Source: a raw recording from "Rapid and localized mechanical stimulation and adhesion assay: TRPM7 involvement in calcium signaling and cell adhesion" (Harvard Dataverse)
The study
The authors vibrate the soft gel beside human umbilical vein endothelial cells (HUVECs) and record intracellular calcium. One series varies the gel coating (full fibronectin, 5% fibronectin, none); another compares TRPM7 siRNA with non-targeting siRNA.

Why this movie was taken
It is one of many single-field recordings, from the no-coating group: 20 kPa polyacrylamide without crosslinker or fibronectin, no siRNA, 37 C. Left: DIC. Right: same field, YPet/ECFP ratio of the Cameleon calcium FRET sensor (higher = more calcium), log colour scale: blue <=1.5, cyan 2.0, green 2.7, yellow 3.7, red >=5. Brightness follows sensor fluorescence; colour in dim areas is unreliable. 40x widefield; about 0.4 µm per pixel (inferred). 16 unevenly spaced frames: 0-150 s every 30 s (frames 1-6), then 242, 247, 257, 267, 277, 287, 297, 327, 357 and 387 s. Stimulus logged between frames 6 and 7: imaging paused, a glass probe was set on the gel about 6 µm from the cell edge, vibrated briefly (about 207 Hz) and lifted. The vibration is not filmed, the exact stimulus time within the gap is unknown and the probe position is not logged. Fluorescence was smoothed and background-subtracted, with no bleach or drift correction. Other objects in the field are not identified.

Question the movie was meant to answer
Does the calcium ratio of a cell on uncoated gel differ before and after the vibration, and if so where and for how long?

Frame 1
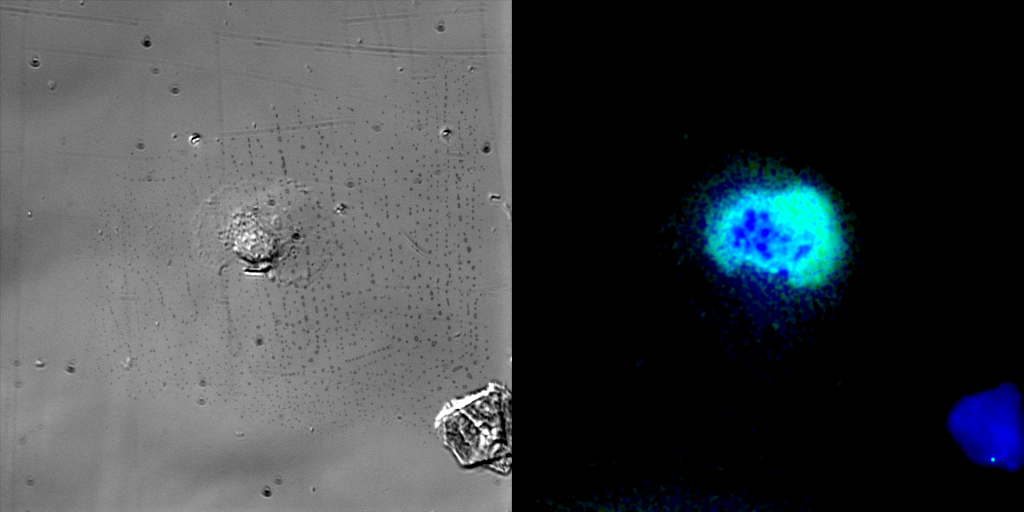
The subject is a single HUVEC on a soft polyacrylamide gel without a fibronectin coating. Endothelial cells normally keep cytosolic calcium low by pumping it into the ER and out across the plasma membrane; a mechanical load can raise it through stretch-sensitive entry, with TRPM7 the candidate channel in this study, or through store release. In Cameleon, calcium-bound calmodulin folds onto its target peptide, bringing ECFP close to YPet and raising the ratio. Fibronectin would normally let integrins couple the cytoskeleton to the gel, so this experiment asks whether a nearby vibration still reaches the calcium machinery when that link is not supplied.

The cell is unstimulated and appears to be at a low to moderate calcium level. It has a granular, raised body within a thin, faint skirt of cytoplasm, so it is attached and at least partly spread, perhaps through matrix it secreted or serum proteins. The ratio is about 2 in the smoother half of the cell beside the granular body, which may also hold the nucleus, about 1.9 on the far side, and nearer 1.6 in patches over the granular body. Those patches may reflect vesicles, autofluorescence or thickness rather than truly lower calcium. The separate angular object has a uniformly low ratio and is unidentified, possibly autofluorescent debris. One frame cannot show whether this baseline is steady.

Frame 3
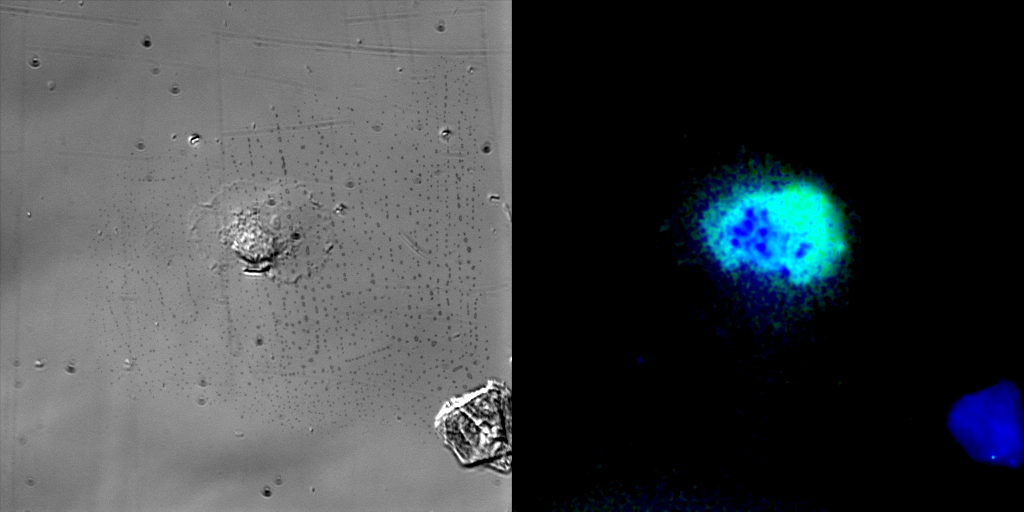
The unstimulated cell holds its calcium nearly steady over this first minute (this is the third frame, about 60 s by the acquisition log). Entry and ER leak are probably balanced by pumping. The ratio stays near 2, with only a slight, patchy upward shift on the higher-ratio side, too small to call a calcium signal. No wave or spike appears, although one lasting a few seconds could fall between frames. The low-ratio patches persist over the granular body, so they are not random noise; vesicles or another structural effect remains more likely than stable pockets of low cytosolic calcium.

The thin skirt's scalloped margin is clearer in DIC, perhaps because lamellae are ruffling or spreading, but a small focus shift could do the same. The cell evidently keeps some attachment without supplied fibronectin.

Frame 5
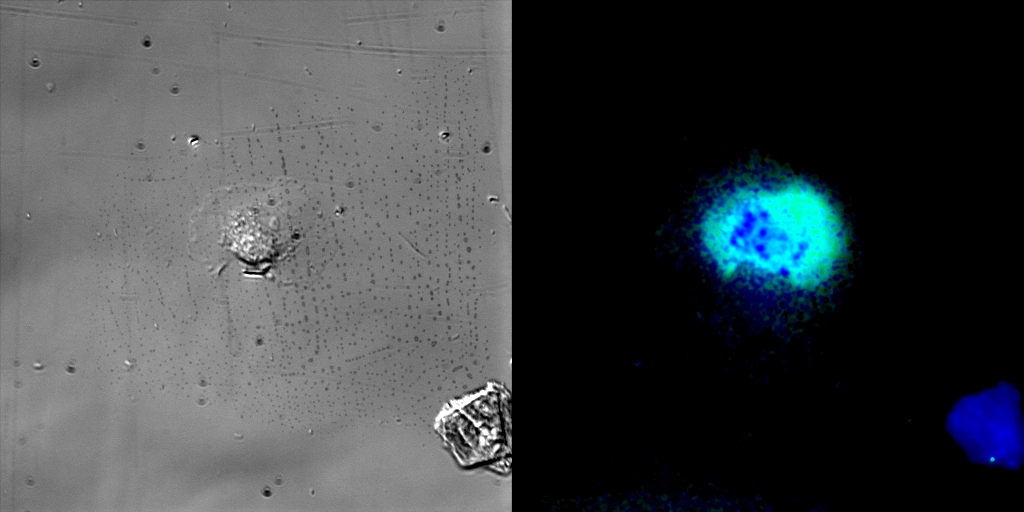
The cell still holds resting calcium nearly steady through the fifth frame (120 s by the acquisition log). Its ratio stays near 2, with the side beside the granular body slightly higher, and the small patchy differences do not build into a spike or spreading wave. Entry and leak therefore still appear balanced by pumping, at least at this sampling rate.

The thin skirt is less static. Its scalloped edge on the higher-ratio side fades in DIC, while a short ridge sharpens at the opposite lower margin. Lamellae are probably folding and flattening, as actin-driven ruffles do; a single focus change is less likely to flatten one margin while sharpening another. A small sensor-bright spot appears at the ridge in this last frame, with a ratio near 2. Thicker, folded cytoplasm would gather more sensor there, so this is not clear evidence of local calcium entry.

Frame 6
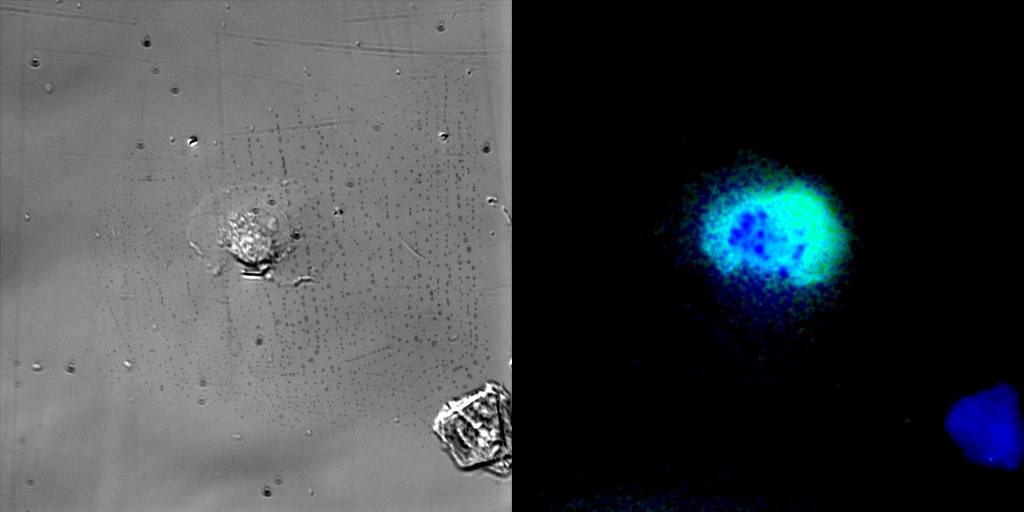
The cell ends its unstimulated baseline (the sixth frame, 150 s by the acquisition log) with calcium still near rest. The cytoplasm beside the granular body stays slightly above 2. The ratio over the body slips a little, so its low patches look more joined; with no bleach correction, a little YPet bleaching could do this as easily as a small fall in calcium. No spike or wave appears in the six baseline frames, giving a steady reference for the vibration that follows.

The skirt's margin is more active than the calcium. The lower ridge fades, while new short ridges sharpen along the left edge and the lower margin on the higher-ratio side. Such turnover within 30 s fits actin-driven ruffles rising and flattening, probably on weakly anchored lamellae. The sensor-bright spot fades with its ridge, supporting folded, thicker cytoplasm over local calcium entry. The ruffles therefore move without a detectable calcium change at this sampling.

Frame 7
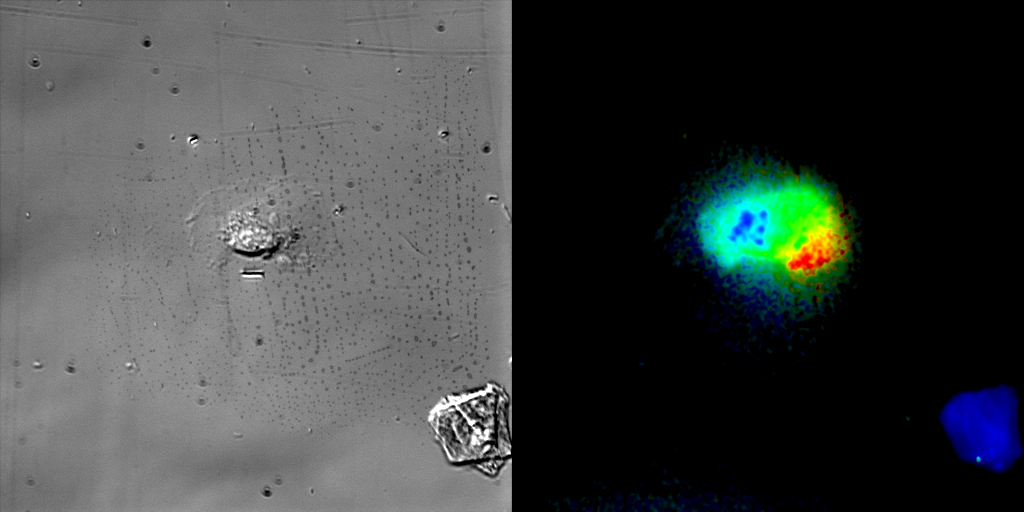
After the vibration, the cell has a strong, lopsided calcium rise (seventh frame, 242 s by the acquisition log). Calcium is highest in the cytoplasm at the lower margin beside the granular body, where the ratio climbs from about 2 to 4-5 or more. It grades through roughly 2.7 in the upper part of that side to about 2.1 on the far side, a small rise from 1.8-1.9; the low patches over the granular body lift slightly too. The angular object stays low, arguing against a general optical shift.

Diffusion should flatten such a gradient within seconds to tens of seconds, so local entry, perhaps through stretch-sensitive channels such as TRPM7, or store release is probably recent or still active, with a weaker signal reaching the rest of the cell. In fibronectin-coated HUVECs given a similar vibration, removing external calcium abolished most responses, while blocking store release left mostly local ones (PMC3203865). This frame cannot separate these sources, show whether the peak has passed, or place the hotspot relative to the probe.

The skirt on the responding side has collapsed: its lower ridge is gone, crumpled membrane lies closer to the granular body, and the sensor-filled edge has withdrawn about 4 µm. The granular body has also moved about 4 µm away from a bar-shaped mark under that margin. Contraction, slipping on weak attachments or probe displacement could explain this.

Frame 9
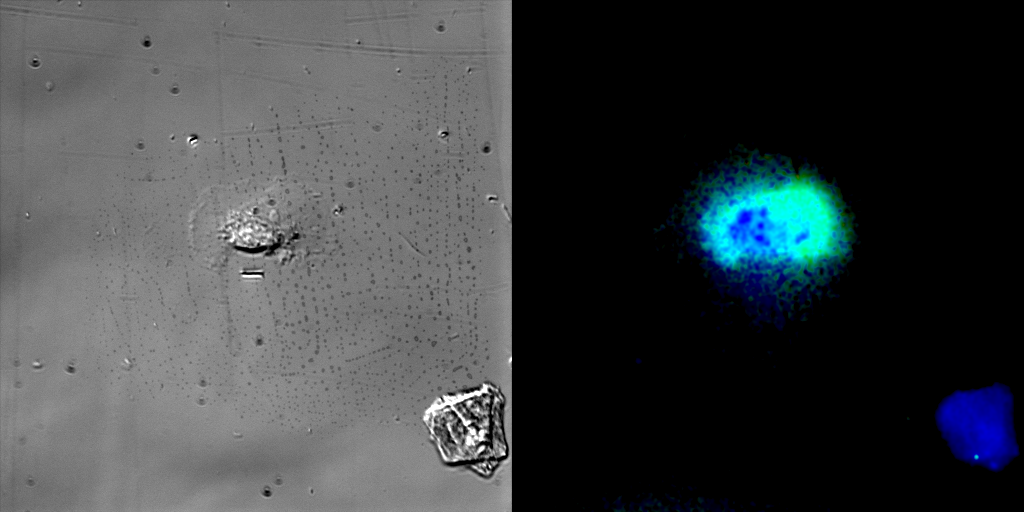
The cell clears its calcium rise within about 15 s (ninth frame, 257 s by the acquisition log). By 247 s the hotspot has shrunk toward the lower margin but still reads about 4. Ten seconds later it is gone, and that side is only slightly above 2, close to its resting level and bias.

The far side also falls, from about 2.05 to 1.9, back into its resting range, instead of gaining calcium from the hotspot, so diffusion alone does not explain the loss. More likely the source closed and calcium was removed, as pumps in the ER and plasma membrane do in other endothelial cells, perhaps helped by mitochondria. The persistence of the hotspot at 247 s suggests that entry or release was still active, or had only just stopped. Decay alone cannot tell TRPM7 entry from store release.

As calcium falls, the responding side keeps pulling in: its sensor-filled lower edge withdraws about 4 µm more between 242 and 257 s, though falling sensor brightness may exaggerate this, and the granular body retreats another 1-2 µm. Contraction or elastic recoil of loosened cytoplasm are both possible. The low-ratio spot seen at rest in this side reappears among dark granules, about 6 µm farther in, as expected for vesicles carried with the withdrawing cytoplasm. The left skirt ridge softens, but the cell stays attached.

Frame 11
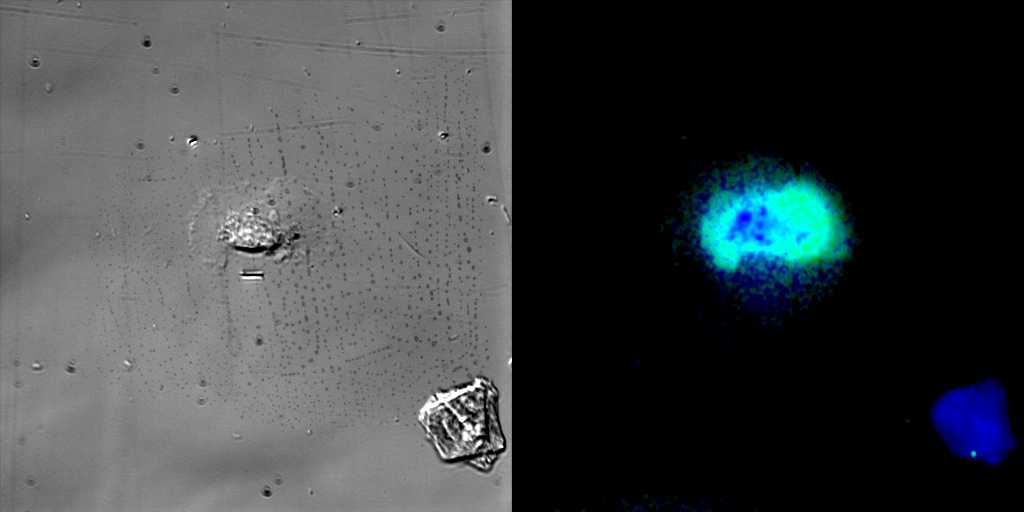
The cell holds calcium near rest for the 20 s after its transient (eleventh frame, 277 s by the acquisition log), with no second spike or spreading wave. The lower-margin hotspot does not return: that side stays only slightly above 2, keeping its pre-vibration bias. Whatever opened during the response, channels or ER release sites, has probably closed or is now matched by pumping; sustained entry too small for this sensor to show remains possible.

The far side reads 1.9 at 257 and 267 s and about 2.0 at 277 s, at or slightly above its value before the vibration, so there is no undershoot of the kind that overactive pumps might leave. The low patches over the granular body shrink a little. These steps are as small as the frame-to-frame scatter and could come from focus or cell shape.

The fast withdrawal of the responding side has also slowed almost to a stop, leaving crumpled membrane beside the granular body. The rest of the skirt stays spread and its left-hand ridges look somewhat crisper, so ruffling probably continues without a clear calcium signal, as before stimulation.

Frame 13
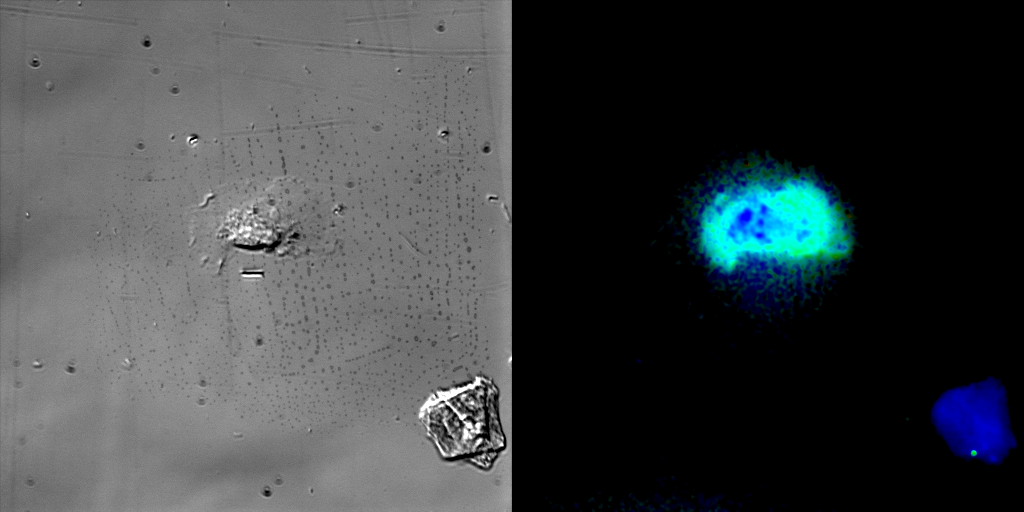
The cell keeps calcium near rest through the thirteenth frame (297 s by the acquisition log), about 40 s after its transient cleared. The side that responded stays only slightly above 2, the far side is near 2, and the low patches over the granular body persist, so entry and leak still appear matched by pumping.

The skirt is livelier. A thick, short ridge stands up at its upper-left edge by 287 s and sharpens further by 297 s, when a second one is prominent at the lower-left margin. Lamellae are probably lifting into actin-driven ruffles again; the ridges appear at separate places while the neighbouring edge changes little, which a focus shift would hardly produce.

A small patch of cytoplasm also becomes sensor-brighter at the lower margin on the higher-ratio side, with a thin higher-ratio rim beside a low spot. A fold thickening or moving there could produce that pairing, and the signal is dim, so this is not convincing evidence of renewed calcium entry.

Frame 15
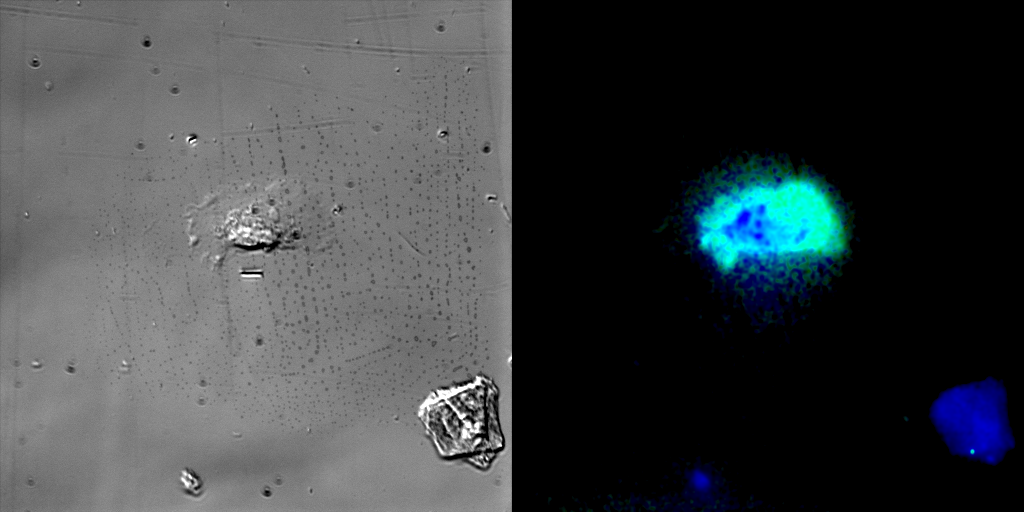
The cell keeps calcium near rest through the fifteenth frame (357 s by the acquisition log), about 100 s after its transient cleared. The side that responded reads only slightly above 2, within its earlier bias, and the low patches over the granular body persist. No second spike or wave appears at this 30 s sampling, so the source opened around the vibration has probably stayed closed, or any remaining entry is balanced by pumping.

The skirt keeps remodelling. By 327 s the sensor-bright patch at the lower margin on the higher-ratio side has become a curved rim around a low spot, matching a faint rounded outline in DIC; by 357 s the rim and spot are gone. That favours a lamellar fold or small bleb rising and flattening over renewed calcium entry. The crumpled membrane left beside the granular body on this side smooths away, and the cell now ends there in a straighter, slowly receding edge. On the left, the upper ridge sinks while the edge below it thickens into a sensor-bright lobe by 357 s. Ruffling therefore continues without a clear calcium signal.

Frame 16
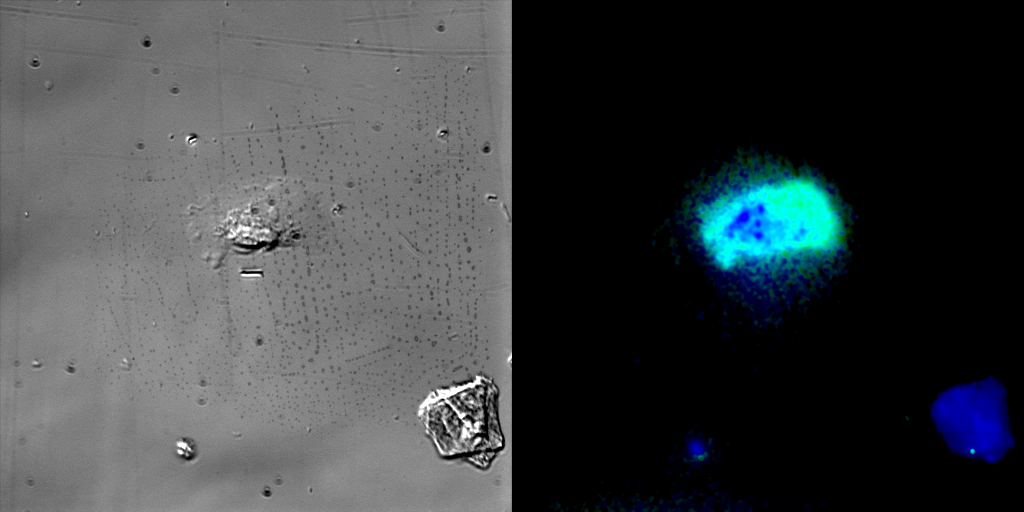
The cell ends the recording with calcium still near rest (387 s), 130 s after its transient cleared. The side that responded is again only slightly above 2, and the low patches over the granular body keep their positions, as expected for a fixed structure rather than shifting calcium.

The skirt flattens on the left: its scallops fade, the sensor-bright lobe there withdraws about 1 µm, and the cytoplasm becomes smoother, so lamellae are probably settling between ruffles. The lower-left projection stays. The lower edge on the responding side creeps in by about another micrometre. A relief change under the granular body could be slight contraction or refocusing. The small object below the cell, in view since 327 s, moves about 13 µm in this last 30 s, so it is loose.

Across the movie, this cell on uncoated gel shows one mainly local rise beside the granular body, with a slight rise elsewhere, seen at 242 and 247 s and gone by 257 s; its onset and true peak fall in the unfilmed gap. Supplied fibronectin was therefore not required for a rise after stimulation, but without a probe-only control, vibration cannot be separated from probe placement or lifting, nor TRPM7 entry from store release.

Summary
A resting endothelial cell keeps cytosolic calcium low by balancing entry and ER leak against pumping. A mechanical load can tip that balance through stretch-sensitive channels or store release. This HUVEC, partly spread without supplied fibronectin, held its Cameleon ratio near 2 from 0 to 150 s, slightly higher in the cytoplasm beside the granular body. At 242 s, after the unfilmed stimulus, that side had risen steeply, to about 4-5 or more at its lower margin, while the far side rose only from 1.8-1.9 to 2.1. The hotspot had shrunk at 247 s and was gone by 257 s, probably because the source closed and pumps cleared the calcium. The ratio then stayed near rest to 387 s, with no second rise and no undershoot. The skirt on the responding side collapsed and the granular body drew back about 4 µm across the gap; both withdrew further by 257 s and did not return. Elsewhere the skirt kept forming and losing ridges, probably actin-driven ruffles.

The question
The movie answers partly. Yes, the ratio differs: six baseline frames (0-150 s) sit near 2, whereas 242 and 247 s show a strong rise, highest at the lower margin beside the granular body and only about a tenth above baseline on the far side. Frames from 257 to 387 s are back near baseline. The rise was thus seen for at least 5 s and ended between 247 and 257 s. Its onset, true peak, early spread and full duration are hidden in the 92 s gap. With a far-side gain well under half that of the responding side, it resembles the local responses that were a 20% minority on fibronectin in the group's earlier study (PMC3203865). One cell without a probe-only control cannot assign the rise to vibration rather than probe contact, although that study reports no response to slow manual stretch of equal size (data not shown). Another uncoated cell in this dataset showed no rise after the same gap, so the response is not universal.

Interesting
First, the side with the slightly higher resting ratio is the side that responded. It could hold more channels or ER, or simply have faced the probe; a second uncoated cell and a fibronectin-coated one also responded at the margin facing the same side of the field, which favours probe side, though its position is unlogged. Confidence is low. Stimulating the same cell from opposite sides, with an ER marker, would test this.

Second, the responding margin withdrew about 4 µm across the gap, some 4 µm more as calcium fell to rest by 257 s, and a further 3-4 µm, slowly, by 387 s. Calcium-triggered myosin contraction could start with the signal and outlast it, but weak adhesion, elastic recoil or probe displacement could do the same; the loose angular object also shifted. The withdrawal is clear, its cause is not. Probe-only controls, BAPTA and blebbistatin would help.

Third, skirt ridges came and went without a detectable calcium change, suggesting ruffling that needs no global calcium signal. Confidence is moderate, since brief or membrane-local signals could be missed. Faster TIRF imaging with actin and membrane-targeted calcium sensors would test it.

